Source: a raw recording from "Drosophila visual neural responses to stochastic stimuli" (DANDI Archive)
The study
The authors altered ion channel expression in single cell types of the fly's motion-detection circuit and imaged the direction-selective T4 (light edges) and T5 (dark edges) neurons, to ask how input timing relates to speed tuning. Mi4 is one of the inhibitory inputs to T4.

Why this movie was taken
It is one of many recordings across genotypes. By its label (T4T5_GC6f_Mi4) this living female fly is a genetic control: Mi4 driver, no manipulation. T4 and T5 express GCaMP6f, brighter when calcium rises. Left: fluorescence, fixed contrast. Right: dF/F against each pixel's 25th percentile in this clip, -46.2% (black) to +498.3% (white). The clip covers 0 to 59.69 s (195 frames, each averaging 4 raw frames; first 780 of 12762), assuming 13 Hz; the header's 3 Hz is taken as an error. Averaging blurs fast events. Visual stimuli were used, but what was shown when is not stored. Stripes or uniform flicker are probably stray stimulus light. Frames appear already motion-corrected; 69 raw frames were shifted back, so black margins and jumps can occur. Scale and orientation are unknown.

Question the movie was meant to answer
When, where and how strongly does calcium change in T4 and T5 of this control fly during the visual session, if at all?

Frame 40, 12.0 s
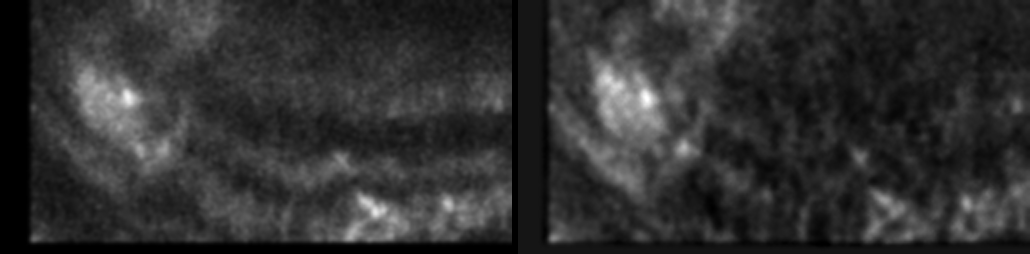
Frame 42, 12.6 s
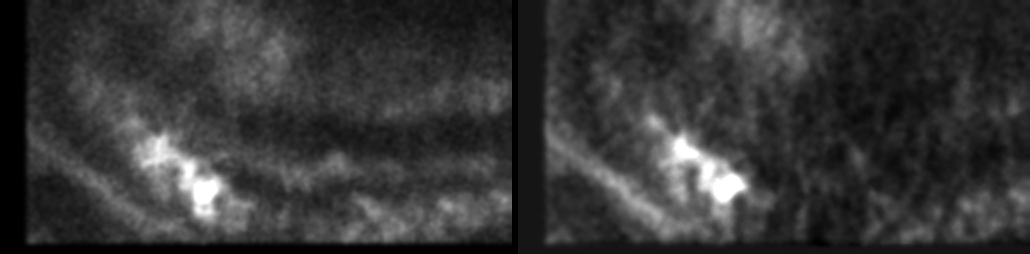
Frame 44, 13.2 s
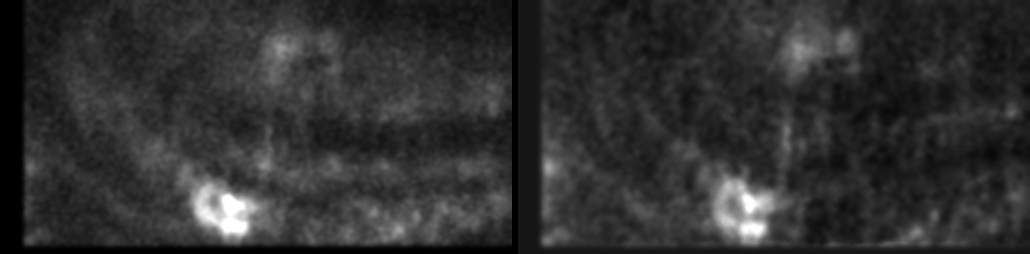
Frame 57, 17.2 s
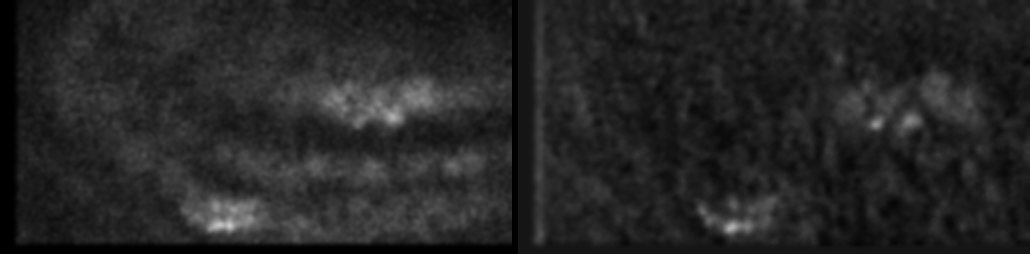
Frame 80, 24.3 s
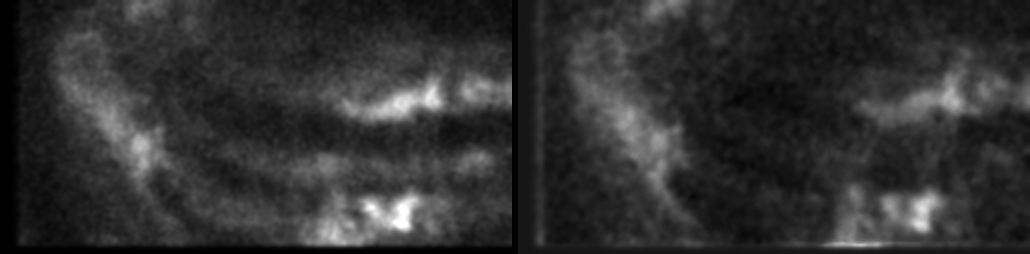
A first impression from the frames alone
Unequal burst intervals fit an evenly timed stimulus whose edge reaches this site earlier in the reverse direction. The notes put the waves near 12, 24.5, 34 and 45.5 s, so the gaps are uneven (about 12.5, 9.5 and 11.5 s). Activity itself restarts more evenly after quiet spells: about 8.3, 21.8, 32.9, 45.5 and 56.9 s. One quarter of the 48.6 s repeat is about 12.15 s. A grid of that spacing puts the last two waves roughly 2.3 to 3 s earlier in their cycle than the first two. Local activity mostly comes before waves 1 and 2 and mostly after waves 3 and 4. T4/T5 terminals are known to be retinotopic. My inference is that one slow edge per cycle crosses the field, and that the imaged site lies off the middle of its path, so it is reached late in one direction and early in the other. Much of the 'local activity between waves' would then be the same edge at other visual positions, with no need for a separate stimulus change.

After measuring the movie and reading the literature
Moving edges reach each fly's neurons at different times
In four of six fly recordings, uneven gaps between bursts of motion-neuron activity fit an evenly paced stimulus that crosses the view twice one way and twice back, so a patch of brain is reached late one way and early the other; only one fly had a clearly different gap pattern to test this, and the stimulus log is missing.

T4 and T5 neurons form an orderly map of visual space, and each answers an edge as it crosses its small part of that space. A patch away from the middle of an edge's path is met late on the way out and early on the way back, so even stimulus timing gives uneven responses. The first reader inferred this from one movie. The timing part largely holds; two other parts do not.

What counts against it first. Activity does not restart evenly from quiet five times; in the main movie quiet ends only near 8.6, 32.9 and 57.2 s, and part of the rise is frame-wide light. With waves masked, local activity does not mirror about both midpoints, and it lasts longer than the waves, so it is not shown to be the same edge. The fifth wave lies beyond the clip. Pixel-by-pixel reversal of arrival order is robust in 1 of 4 flies; in the main movie it fails for waves 1-3 and 2-4.

What supports it. Using the same windows in all flies, the main movie's waves rise at 12.15, 24.46, 34.0 and 46.3 s; light subtraction changes nothing. Three of four measurable flies share a half-offset of 1.0-1.3 s. The fourth, 15982581, has gaps of 12.0, 5.2 and 12.6 s and a half-offset of 3.3-3.6 s. Yet the midpoint of waves 1 and 3 is 22.9-23.2 s, and of waves 2 and 4 35.1-35.5 s, in 4 of 4. In 15982581, pixels reached later going out are reached earlier coming back (r = -0.75 and -0.83 with hand-set windows; -0.76 and -0.38 with common windows). Stray light steps about every 12 s, cleanly in two flies. One fly therefore carries the discriminating test.

Could processing cause it? Averaging four raw frames limits timing to about 0.3 s, far below the 2.5-7 s shifts. Per-pixel baselines and the contrast setting change brightness, not order. Motion-correction blanks the left margin in some frames, but 15982581 lists no large shifts. The assumed 13 Hz scales all times together and cannot make gaps unequal. The 60 s excerpt hides later cycles.

Seen: wave times, directions, midpoints, light steps. Inferred: edges, their polarity and axis, and each site's position. The claim covers four flies: two Mi4 controls besides the Mi1-slo fly and 15982581, itself an Mi4 control; it is not shown in 15982908 or 15982984.

The source paper could not be opened. The nearest opened paper starts T4/T5 sessions with light and dark moving edges. What remains new is only a recovered timetable for this dataset.

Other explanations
Truly uneven stimulus timing. For: three of four flies share nearly the same gaps, so alone they cannot exclude it. Against: 15982581 has different gaps with the same midpoints, and light steps are even in the 2 clean flies. About 8%.
A different stimulus schedule in 15982581. Against: midpoints match within 0.2-0.5 s, and latency reverses within that fly. About 4%.
Up/down edges or other short epochs between sweeps, explaining local activity. For: local events last longer (median 1.85-2.15 vs 1.23-1.54 s), the 1-3 mirror test fails, and PMC13211874 uses four directions. Against: no 6 s light step stands out, though the sampling was coarse. About 35% for part of the local activity, and does not conflict with the main explanation.
Spontaneous or movement bursts. Against: main vs 15983061 r = 0.82 at zero shift, best of 195. About 2%.
Wave timing due to stray light. Against: wave times do not change after light subtraction. About 1%.
Motion-correction jumps. Against: 15982581 lists no large shifts and shows four waves. About 1%.

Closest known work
Nearest: PMC13211874 (opened in part): T4/T5 recordings 'always started' with ON and OFF edges moving in four directions, 20 deg/s, for automated ROI selection. Same: light and dark moving edges open a T4/T5 session. Differs: another study, four directions; no unequal-interval or midpoint analysis in the passages read.
PMC5047565 (opened in part): maps of T4/T5 terminals answering gratings in different directions. Differs: gratings, no arrival-time reversal in the passages read.
PMC7069908 (opened in part): review; each lobula plate layer encodes a different direction. Differs: no edge-arrival timing in the passages read.
PMC3348898 (abstract opening only): response phase to a slowly moving stimulus maps human visual cortex. Same logic, different system.
Left as new: only the recovered timetable and offsets for this dataset.

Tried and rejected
Whole-trace time reversal vs forward shift: reversal better in 15982950 (0.62 vs 0.53), 15982581 (0.88 vs 0.76), barely in 15983061 (0.45 vs 0.43); forward better in 15982832 (0.65 vs 0.78), 15982908 (0.26 vs 0.81), 15982984. Plane fit of rise time: good only in 15982581 (R2 0.52-0.75; elsewhere mostly 0.02-0.20, once 0.41). Preference for waves 1-2 vs 3-4 repeats weakly pixel by pixel in 15982581 (r = 0.29). Local-only mirror: pair 2-4 peaks at 35.4-35.9 s in 3 of 3, but pair 1-3 at 25.4, 22.3, 27.5 s and forward lags score about as well. Pixel latency with common windows: reversal holds only in 15982581, since local events enter the wide windows.

